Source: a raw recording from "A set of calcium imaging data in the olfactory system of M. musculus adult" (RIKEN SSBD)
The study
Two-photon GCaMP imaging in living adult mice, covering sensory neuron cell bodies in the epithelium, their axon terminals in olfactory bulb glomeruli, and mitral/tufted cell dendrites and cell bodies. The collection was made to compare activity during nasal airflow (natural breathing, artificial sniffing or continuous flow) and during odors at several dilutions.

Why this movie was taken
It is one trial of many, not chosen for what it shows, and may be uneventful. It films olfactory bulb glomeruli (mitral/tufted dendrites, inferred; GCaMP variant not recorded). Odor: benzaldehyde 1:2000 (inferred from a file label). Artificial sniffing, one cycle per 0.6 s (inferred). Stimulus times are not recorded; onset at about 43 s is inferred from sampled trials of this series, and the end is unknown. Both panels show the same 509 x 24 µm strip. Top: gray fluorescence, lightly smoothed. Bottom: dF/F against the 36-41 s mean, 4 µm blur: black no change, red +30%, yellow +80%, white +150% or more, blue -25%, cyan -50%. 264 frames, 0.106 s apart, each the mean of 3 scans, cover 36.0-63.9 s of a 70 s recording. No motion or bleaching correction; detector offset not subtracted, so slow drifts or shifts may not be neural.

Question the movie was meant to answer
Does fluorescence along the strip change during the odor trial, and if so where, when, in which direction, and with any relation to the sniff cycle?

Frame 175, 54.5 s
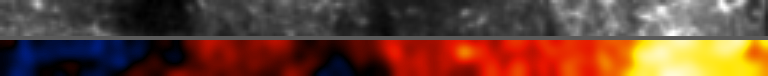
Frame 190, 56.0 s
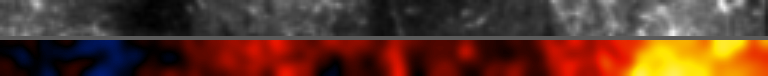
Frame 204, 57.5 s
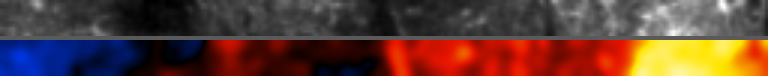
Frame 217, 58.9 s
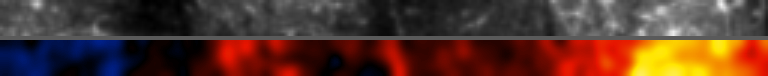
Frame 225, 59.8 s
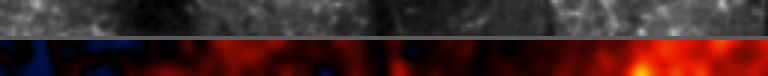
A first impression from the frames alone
Both glomeruli dip near 56 s and rise again to about 57.5 s, one smoothly and one in sniff pulses. Seen: the far tufts miss a peak and fall to about +71-73% by 56.0-56.3 s, then climb to about +93% with hardly any sniff modulation. The first glomerulus falls to about +10% at 56.0 s and returns to about +22-27% by 57.5 s, still pulsing. Passive calcium decay after odor offset cannot rise again. Inference: a shared dip and return suggests a common cause, such as a valve transient followed by residual odor from tubing or mucus, an off-response in the receptor neurons, or relief from inhibition. The smooth rise in one region and the pulsed rise in the other are not explained by one simple volley source; tonic drive of very sensitive receptors is one guess.

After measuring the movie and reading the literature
Smell signal dips, then briefly returns
In one recording from a mouse's smell centre, signals in two spots fell about when the odor probably ended, recovered partly for just over a second, and then faded; this was seen once, and odor left in the tubing or nose is the likeliest but untested reason.

What cannot be tested comes first: there is one odor trial (1 of 1), no odor repeat, no valve or odor trace and no sensory-axon recording among these files. The event is seen; its cause is untested.

When an odor stops, calcium in bulb dendrites should fade. Here, in two odor-driven regions, it fell, partly recovered, and then faded. The far tufts dropped to 113.8% at 56.20 s and rose to 139.7% at 57.37 s; the first glomerulus dropped to 28.6% at 55.89 s and rose to 42.0% at 57.26 s. With exact one-sniff averaging, the largest rises were 25.7 and 12.6 points. The largest before odor were 9.0 and 4.8, and during the odor plateau 15.0 and 7.0. So it exceeds both nulls, by less over the plateau than my first test suggested.

The rise appears in 7 of 7 strips of the glomerulus and 5 of 5 of the far tufts, but 0 of 3 in the network between them and 1 of 18 elsewhere. Adjacent strips are not independent. Frames are not repeated, lateral shifts are small, and averaging three scans cannot create a one-second rise. Depth movement was not measured.

The same field (structure correlation 0.97) in the airflow trial shows no rebound in 0 of 12 strips. That argues against airflow ending alone. It is not an odor repeat.

The two textures are real, but less telling than the reader proposed. The far tufts nearly lose sniff modulation, yet they also do so after the airflow stimulus ends. The glomerulus keeps pulsing, about 95 degrees earlier in the sniff, continuing at about 5% to the last window although it had under 1% before odor. Part of this shift began as a drift during odor.

I favour a drop in odor supply followed by leftover odor (about 55%, inference), because lingering sniff-locked pulses in a glomerulus hardly driven by airflow suggest odor still arriving. Against it: the network's different timing, the phase jump, and the left region's own small phase shift and dip, which leave a small flow change possible. A neural offset response remains at about 30%.

The nearest paper opened, PMC13066794, reports post-odor activity in these dendrites, generally inverted relative to the odor response. What is left as new is a return in the same excited regions, in one trial. The reader's point that passive decay cannot rise again stands; the proposed common cause does not, as yet. A photoionisation trace and repeats would decide.

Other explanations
1. Neural offset response or relief from inhibition: about 30%. For: abrupt fall, smooth far rebound, phase jump; post-odor activity and rebound are published for mouse bulb. Against: the opened paper's post-odor pattern is anticorrelated with the odor pattern, whereas here activity returns in excited regions; a central rebound does not readily give new, lasting sniff-locked pulses.
2. Flow or pressure change at valve switching, alone or added: about 12%, raised because left shifts phase and dips and because far modulation falls in the airflow trial too. Against: the glomerulus barely responds to airflow (+8%), and airflow-off gives a fall without rebound.
3. Motion, focus, bleaching or display: about 3%. Against: stable structure, sharp spatial limits, agreement of gray and color panels. Axial movement was not measured directly. Averaging: each frame is 3 scans (0.1 s) and traces are one-sniff means; a 6-frame mean is 0.64 s and leaves some sniff ripple, but the exact 0.6 s mean gives the same rise, and the rise is visible in single-frame region means. The excerpt begins and ends well away from the event. No projection in depth is described.
4. Light spill from far into the glomerulus: unlikely as main cause, since the zone between lacks the timing and the glomerulus pulses more.
5. Passive decay: does not fit far or glomerulus, whose sniff means rise beyond both nulls.

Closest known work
Nearest opened: PMC13066794 (passages read): mouse mitral/tufted glomerular dendrites after odor offset. Same: activity after PID-verified offset, rebound excitation mentioned. Different: anticorrelated post-odor pattern, 5 s odors, trial averages. Left as new: dip and return in the same odor-excited regions, with an earlier sniff phase in one; one trial only.
PMC3578271 (passages read): juxtaglomerular offset cells and rebound firing after inhibition. Different: cells, not an excited glomerulus that dips and returns.
PMC6597857 (searched for rebound, offset, residual, biphasic; only a reference matched): artificial inhalation imaging.
PMC3761593 (Patterson 2013, odor afterimage; could not be opened; title): a lead only, and possibly closer.
PMC4585128 (no match) and PMC8369031 (only references matched).

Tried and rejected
Repeats: only an airflow sister movie was offered. A first motion script failed on a library option and was replaced by correlation matching. Deconvolution with assumed decay times of 0.3 and 0.6 s showed a gap and renewed drive; the constants are assumed, so it is not proof. A best monotone decay misfits by up to 14.5 points in far, 8.5 in the glomerulus and 4.4 in the network. A strip-wide wave was rejected (strip counts). Pre-odor-only noise test replaced by one that also uses the odor plateau; margins shrank. Sniff-component cancellation was tried and is inconclusive. Far phase shift was downgraded because its post-offset error reaches 53 degrees.

